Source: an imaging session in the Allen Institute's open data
# A 4.3 Hz beat in the visual cortex of a resting mouse

Moving stripes are the standard way to excite the primary visual cortex. In this mouse, while it sat still, they usually left the average recorded cell less active than a blank screen did. They also set the cortex pulsing. About 4.3 times a second, neurons at every recorded depth fell quiet together and then recovered together. On average, recovery came first in cells about 240 µm below the surface. Through all of this the population reported the direction of motion almost without error.

After ten minutes the mouse began to run. The pulsing stopped, and the same stripes now produced a sustained rise in activity. The session thus shows one set of neurons handling the same stimuli in two very different ways.

## The circuit and the experiment

Signals from the eye reach primary visual cortex through the thalamus, whose axons end mainly in layer 4 and the bottom of layer 3. Activity spreads from there through layers 2 and 3. Above them lies layer 1, where the few resident neurons are inhibitory. Cortex also projects back to the thalamus, forming a loop that can oscillate.

The mouse was a six-month-old male whose neurons, excitatory and inhibitory alike, made the fast calcium indicator jGCaMP8s in a form held in the cell body. Two-photon imaging followed 2,367 neurons in eight stacked planes, each 400 µm wide, from 42 to 320 µm deep. Judging by depth and cell density, these run from layer 1 to about the top of layer 4. Each plane was sampled 9.5 times a second. Pairs of planes were scanned in turn, so the column as a whole was sampled 38 times a second, fast enough to follow the beat. Activity is given as the percentage change in fluorescence (ΔF/F).

The head-fixed mouse stood on a disc and had no task. Gratings drifted in eight directions at one cycle per second, for two seconds each, with one-second gaps. There were 120 strong gratings (80% contrast), 120 faint ones (10%) and 15 blanks, intermixed. Five minutes without gratings followed. Apart from twitches, the mouse was still for the first 201 trials. It ran on 46 of the later ones, typically at 38 cm/s. No pupil or eye measurements were available, so arousal can only be inferred.

## Gratings set the resting cortex beating

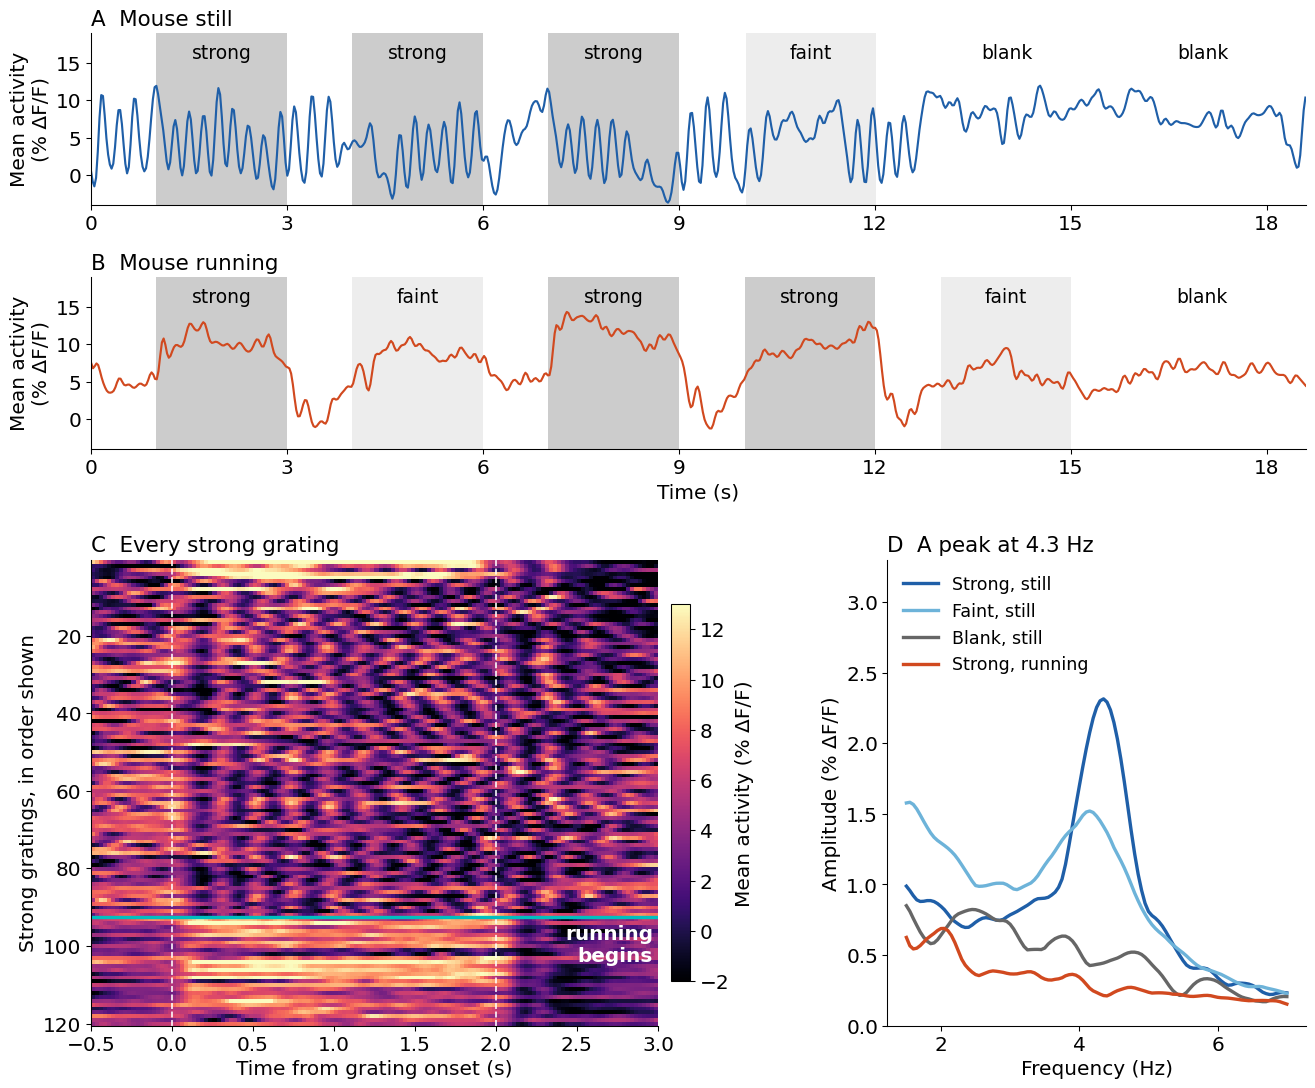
*Average activity of all cells. A and B are example stretches. In C each row is one strong grating, shown between the dashed lines. D gives the size of fluctuations at each frequency.*

In the still mouse, a strong grating evoked a slight, brief rise, a trough at about 0.18 s and a rebound at 0.30 s. Further peaks followed about every 230 ms. A rhythm between 3.5 and 5.5 Hz was the largest fast fluctuation during 74 of 91 strong gratings, 44 of 96 faint gratings and none of 14 blanks. Its frequency was remarkably fixed: with strong gratings, half of the rhythmic trials fell between 4.2 and 4.4 Hz. Faint gratings gave a slightly slower beat, 4.1 Hz, whose first trough and rebound came about 50 ms later.

The circuit appears to keep its own time. The beat was more than four times faster than the grating's cycle. Its phase was partly reset at grating onset, then drifted apart across trials over the next second and a half, although its size held up. The disappearance of a grating could set off a few more cycles.

The beat vanished when the mouse began to run. During strong gratings the median amplitude dropped from 2.7% to 0.5% ΔF/F, and only one of 46 running trials counted as rhythmic. The beat had not been wearing off with time. It showed no downward trend over the still period and was present five seconds before the first steps. Nor did it clearly return during the five gratings shown while the mouse paused, so it seems to belong to prolonged rest rather than to stillness itself.

Electrical recordings have described a 3–6 Hz rhythm in the visual cortex of awake, immobile mice. It is strongest in layer 4 and may be the counterpart of the primate alpha rhythm (Senzai and colleagues, 2019). Other work ties it to the loop between thalamus and cortex (Nestvogel and McCormick, 2022). The beat here is probably that rhythm. A plausible mechanism is that a sudden input recruits a wave of inhibition, from which thalamus and cortex rebound together and start the next cycle. The depolarisation that accompanies arousal would prevent the rebound. The thalamus was not recorded, and other studies have found similar rhythms persisting during movement (discussed by Gao and colleagues, 2021), so the complete shutdown seen here may not be general.

## Nearly every cell joins in

The beat was not the work of a small group. In 96% of neurons, activity was locked to the rhythm of the other cells more tightly than chance allows. The most strongly modulated tenth of the cells supplied only 23% of the total swing. Nor did groups take turns. Nine in ten locked cells peaked within about 18 ms of the population, in a cycle of 230 ms, and essentially none peaked in the opposite phase.

A signal so widely shared could be background glow or movement of the brain. Glow does contribute, but 77% of cells remained locked when all the surrounding fluorescence was subtracted. Under that same test, half of the cell bodies in the top plane were locked, against none of its 38 smaller but similarly bright specks. In deeper planes, where such specks may be pieces of neurons, 41% of them were locked. Most tellingly, a cell's beat was 2.6 times larger when the grating moved in its preferred direction than when it moved at right angles. Neither glow nor movement should follow each cell's own preference.

Seen through calcium, the rhythm looked like a series of interruptions. At the crest of the average cycle, activity reached 7.3% ΔF/F, about the level seen during blanks. In the trough it fell to 0.8%. This suggests a shared withdrawal of drive, or shared inhibition, once per cycle, although calcium smooths fast changes and could hide brief bursts at the crests.

## Gratings lower activity at rest and raise it during running

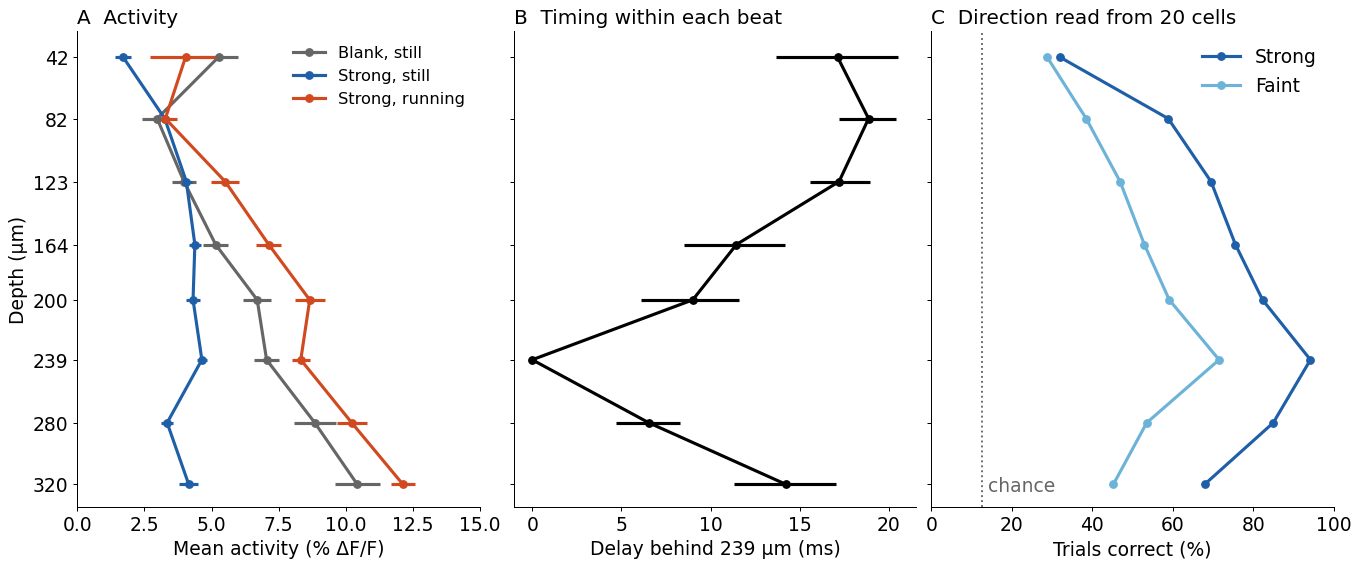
*Three properties by depth. Bars show standard errors in A and 95% intervals in B. Panels B and C are from the still mouse.*

In the still mouse, mean activity was 6.8% ΔF/F during blanks, 5.0% during faint gratings and 4.0% during strong ones. Averaged over directions, strong gratings significantly suppressed 27% of cells and excited about 10%. The loss lay mostly in the deeper planes. At 280–320 µm activity fell from 9.6% to 3.7%, whereas at 82–123 µm it did not change. The same pattern held in raw fluorescence and after full subtraction of the background.

During running, strong gratings brought mean activity to 8.3%, twice the resting figure. This exceeded both the 3.9% seen later during running without gratings and the 6.5% of the only blank shown during running. Activity rose above the preceding gap on 24 of 25 such trials, compared with 33 of 91 at rest, though gaps make a low baseline because activity dips after a grating. Running is well known to enlarge visual responses. Here the average response changed sign. The gratings also affected the mouse, which ran at 37 cm/s during strong gratings and slowed to 22 cm/s by the end of the gaps after them. The neural rise came within about a tenth of a second, well ahead of the change in speed.

Two observations complicate the story. First, the opening five strong gratings gave large responses, averaging 10.7%, though the mouse was not running, and only one was rhythmic. The controlling factor may therefore be alertness, raised first by novelty and later by running. Second, suppression and rhythm were not simply the same thing. Faint gratings with a larger beat had lower mean activity (rank correlation about −0.4), but strong gratings showed no such relation (−0.07). Two strong gratings shown during a pause in running lowered activity without a clear beat.

A likely explanation is that a large grating recruits broad inhibition, which at rest outweighs the excitation reaching the average cell. Arousal would tip that balance the other way.

## The beat comes first at one depth

The cells were nearly synchronous, but the small delays in their calcium signals were orderly. On average, cells at 239 µm led. Those above followed by 9 ms at 200 µm, 11 ms at 164 µm and 17–19 ms in the top three planes. Those below also followed, by about 7 ms at 280 µm and 14 ms at 320 µm. The 239 µm plane was the earliest of all eight on 57% of rhythmic trials.

The firmest comparison is between 239 and 123 µm, because those planes were scanned at the same instant. The deeper one led on 117 of 118 rhythmic trials. The profile was the same in both halves of the still period, and it survived allowance for differences in how quickly each cell's calcium decays. Individual cells also kept their place: within a plane, a cell's delay on one half of the trials predicted its delay on the other half (correlation 0.57).

The leading depth was also the most informative. At 239 µm, 90% of cells distinguished among the directions of strong gratings, against 52% at 82 µm and 64% at 320 µm. Twenty random cells from that plane identified the direction on 94% of held-out trials. Twenty from 82 µm managed 59%, and twenty from 320 µm managed 68%. The advantage remained among cells matched for signal quality.

One would expect this if the plane lay in a zone of strong thalamic input near the border of layers 3 and 4, with each beat entering there and spreading through local synapses. That is a guess. The layer borders were not confirmed, and the lag of the two deepest planes, which should also receive thalamic input, does not fit it neatly.

## The direction of motion survives the beat

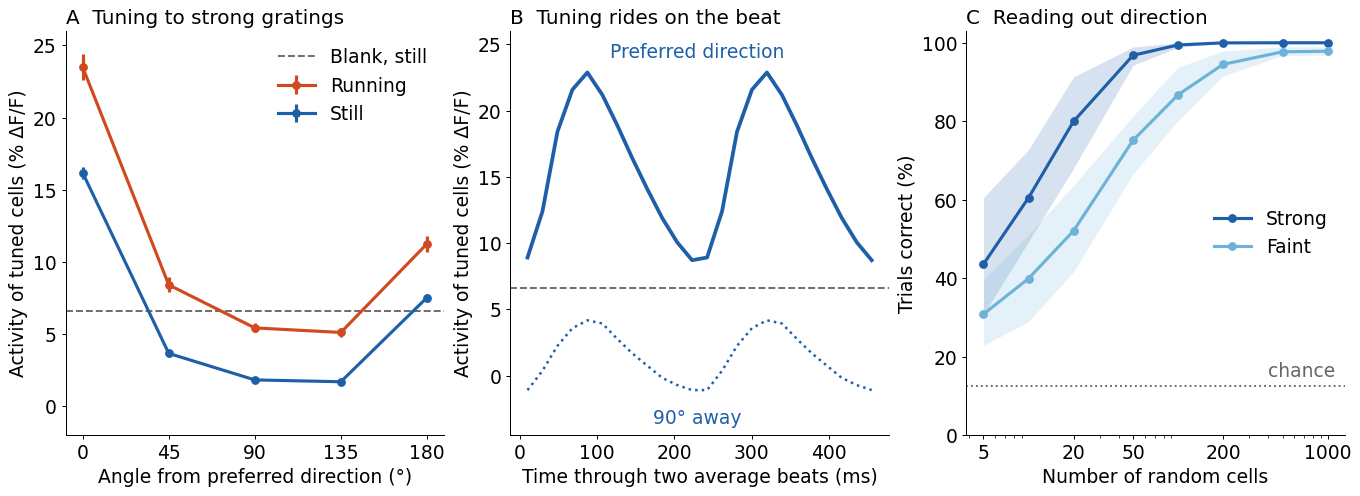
*A and B show tuned cells, with each cell's preference taken from other trials. Dashed lines mark their activity during blanks. C shows accuracy in the still mouse; shading spans 80% of random samples of cells.*

Rhythms of this kind have been reported to reduce visual responsiveness (Einstein and colleagues, 2017), so one might expect a poor representation of the stimulus. It was excellent. In the still mouse, 74% of cells distinguished among the directions of strong gratings and 53% among those of faint ones, where chance would give 1%. Much of this tuning was to the axis of motion: with strong gratings, about a third of tuned cells reliably told their preferred direction from its opposite.

Tuned cells reached 16.2% ΔF/F for their preferred direction and fell to 1.8% at right angles, well below their blank level of 6.6%. Running raised the two responses to 23.5% and 5.4%. At rest, each grating lifted a minority of cells and left the others at or below their blank level. This explains how the average could drop while the message stayed clear.

A linear readout of 20 random cells named the direction of a strong grating on 80% of held-out trials, against a chance level of 12.5%. Fifty cells reached 97%, and the whole population was right on all 91 trials. Faint gratings needed about four times as many cells to reach 80%. The whole population missed only three of 96. All three errors confused opposite directions, and all fell on rhythmic trials, a hint of a small cost.

The pattern across cells was largely the same in both states. A readout trained only on the still mouse was right on 45 of 46 running trials. What differed was the delivery, which at rest appeared to come in packets. Using firing inferred from the calcium signal, 50 cells gave 81% accuracy at the crests of the beat and 34% in the troughs. The calcium itself, which lingers after firing, still gave 85% in the troughs. Preference changed the size of a cell's beat but moved its timing by no more than about 2 ms.

The axis of motion was available before its sign, as expected when the stripes' orientation is visible at once but their movement takes time. A single scan of the population within roughly the first 0.1 s gave the axis of a strong grating on 90% of trials, but the exact direction on only 51%. By 0.35 s, just after the first rebound, direction was right on every trial.

The simplest reading is that fixed connections determine which cells respond, while the rhythm acts as a common gate that determines when they can.

## Horizontal motion is favoured

The directions were not treated equally. Leaving aside the five large opening responses, strong gratings moving horizontally left the still mouse's mean activity at 4.5% ΔF/F, whereas vertical motion pushed it down to 3.0%. Among tuned cells, 32% preferred one of the two horizontal directions and 23% one of the two vertical directions. For faint gratings the imbalance grew to 41% against 16%. It was weakest at the leading depth of 239 µm and at 82 µm, where the mean response was reversed.

Millman and colleagues (2020) found a bias for front-to-back motion at low contrast in layer 2/3. Here the two horizontal directions drove the population equally, so the bias concerned an axis. It could be inherited from the retina and thalamus at this spot in the visual field, or it could reflect eye movements that follow horizontal motion. The session cannot separate these.

## Layer 1 follows different rules during running

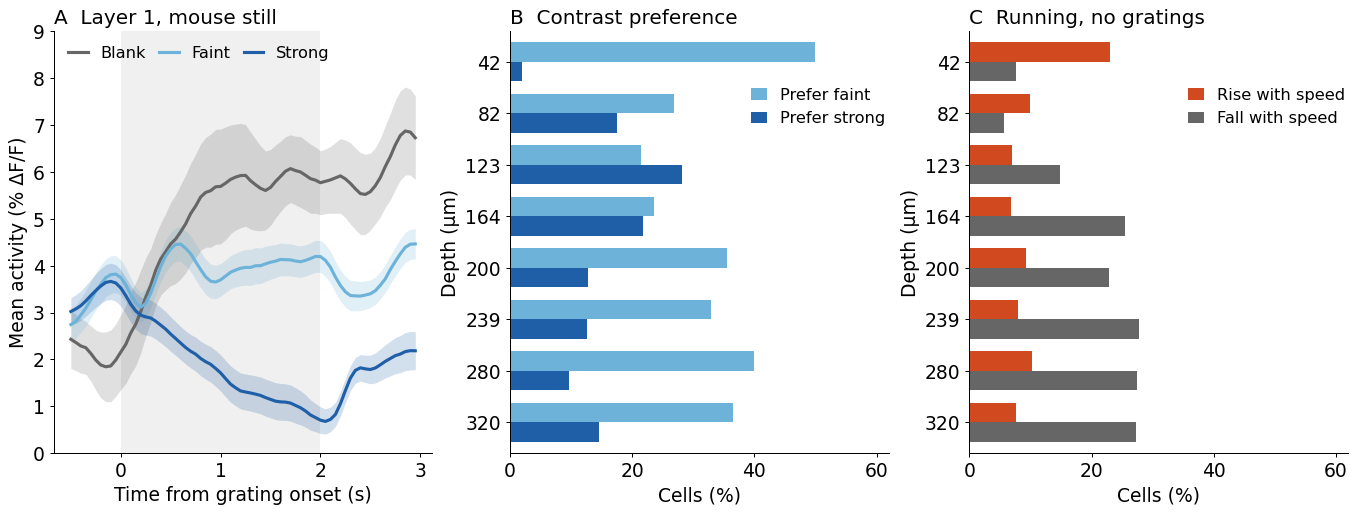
*A shows the 52 cells of the top plane. B counts cells significantly more active at one contrast than the other. C counts cells whose correlation with running speed exceeded 0.2 in either direction.*

The 52 cells at 42 µm were presumably inhibitory, given their position. Contrast turned them down. At rest their activity was 5.3% ΔF/F during blanks, 3.9% during faint gratings and 1.7% during strong ones, declining throughout the two seconds. Twenty-six were significantly more active with faint than with strong gratings, and only one showed the reverse. In the rest of the column the split was less one-sided, 32% against 16%, although strong gratings cut mean activity in the two deepest planes by a similar proportion. Running set layer 1 apart, because it lifted the suppression in the deep planes but not here. Layer 1 cells then reached 10.5% with faint gratings but only 4.0% with strong ones.

They also parted from the deeper cells in the last five minutes, when the mouse alternated between running and standing with no gratings. At 123–320 µm, running lowered mean activity from 5.9% to 3.9%, and cells that fell with speed outnumbered those that rose by 24% to 8%. So running did not simply excite these neurons. It quietened their background activity while enlarging their visual responses. In layer 1, twelve cells rose with speed and four fell, although the average rise came mostly in the first half of this period. Cells at 82 µm leaned the same way.

These changes were widespread enough that 20 random cells told running from standing with 90% accuracy, and 50 cells with 96%. The top plane's specks alone reached 74%, so movement or blood flow may supply part of that signal. Their average brightness, however, did not change with running.

Activation by running and suppression by high contrast are known traits of VIP interneurons, which are inhibited by contrast-loving somatostatin cells (Millman and colleagues, 2020). Layer 1 cells may receive similar inhibition together with an arousal signal. They would then act on the dendrites of deeper neurons most when the animal is active and the scene is weak. Their molecular identity was not available here.

## What this session can and cannot say

This is one column in one mouse, with one major change of state. Running came only late, so its effects during gratings are entangled with time. Slow drift is an unlikely explanation, because the switch was abrupt and the focal planes moved by less than 3 µm. Familiar stimuli are known to evoke stronger rhythms near 5 Hz (Gao and colleagues, 2021), and this animal's earlier experience of gratings is unknown. The prominence of its beat may not be typical.

Within those limits, average activity was a poor guide to what this cortex represented. During strong gratings, the resting circuit was about half as active as the running one and was interrupted four times a second, yet the same neurons signalled the same directions in both.

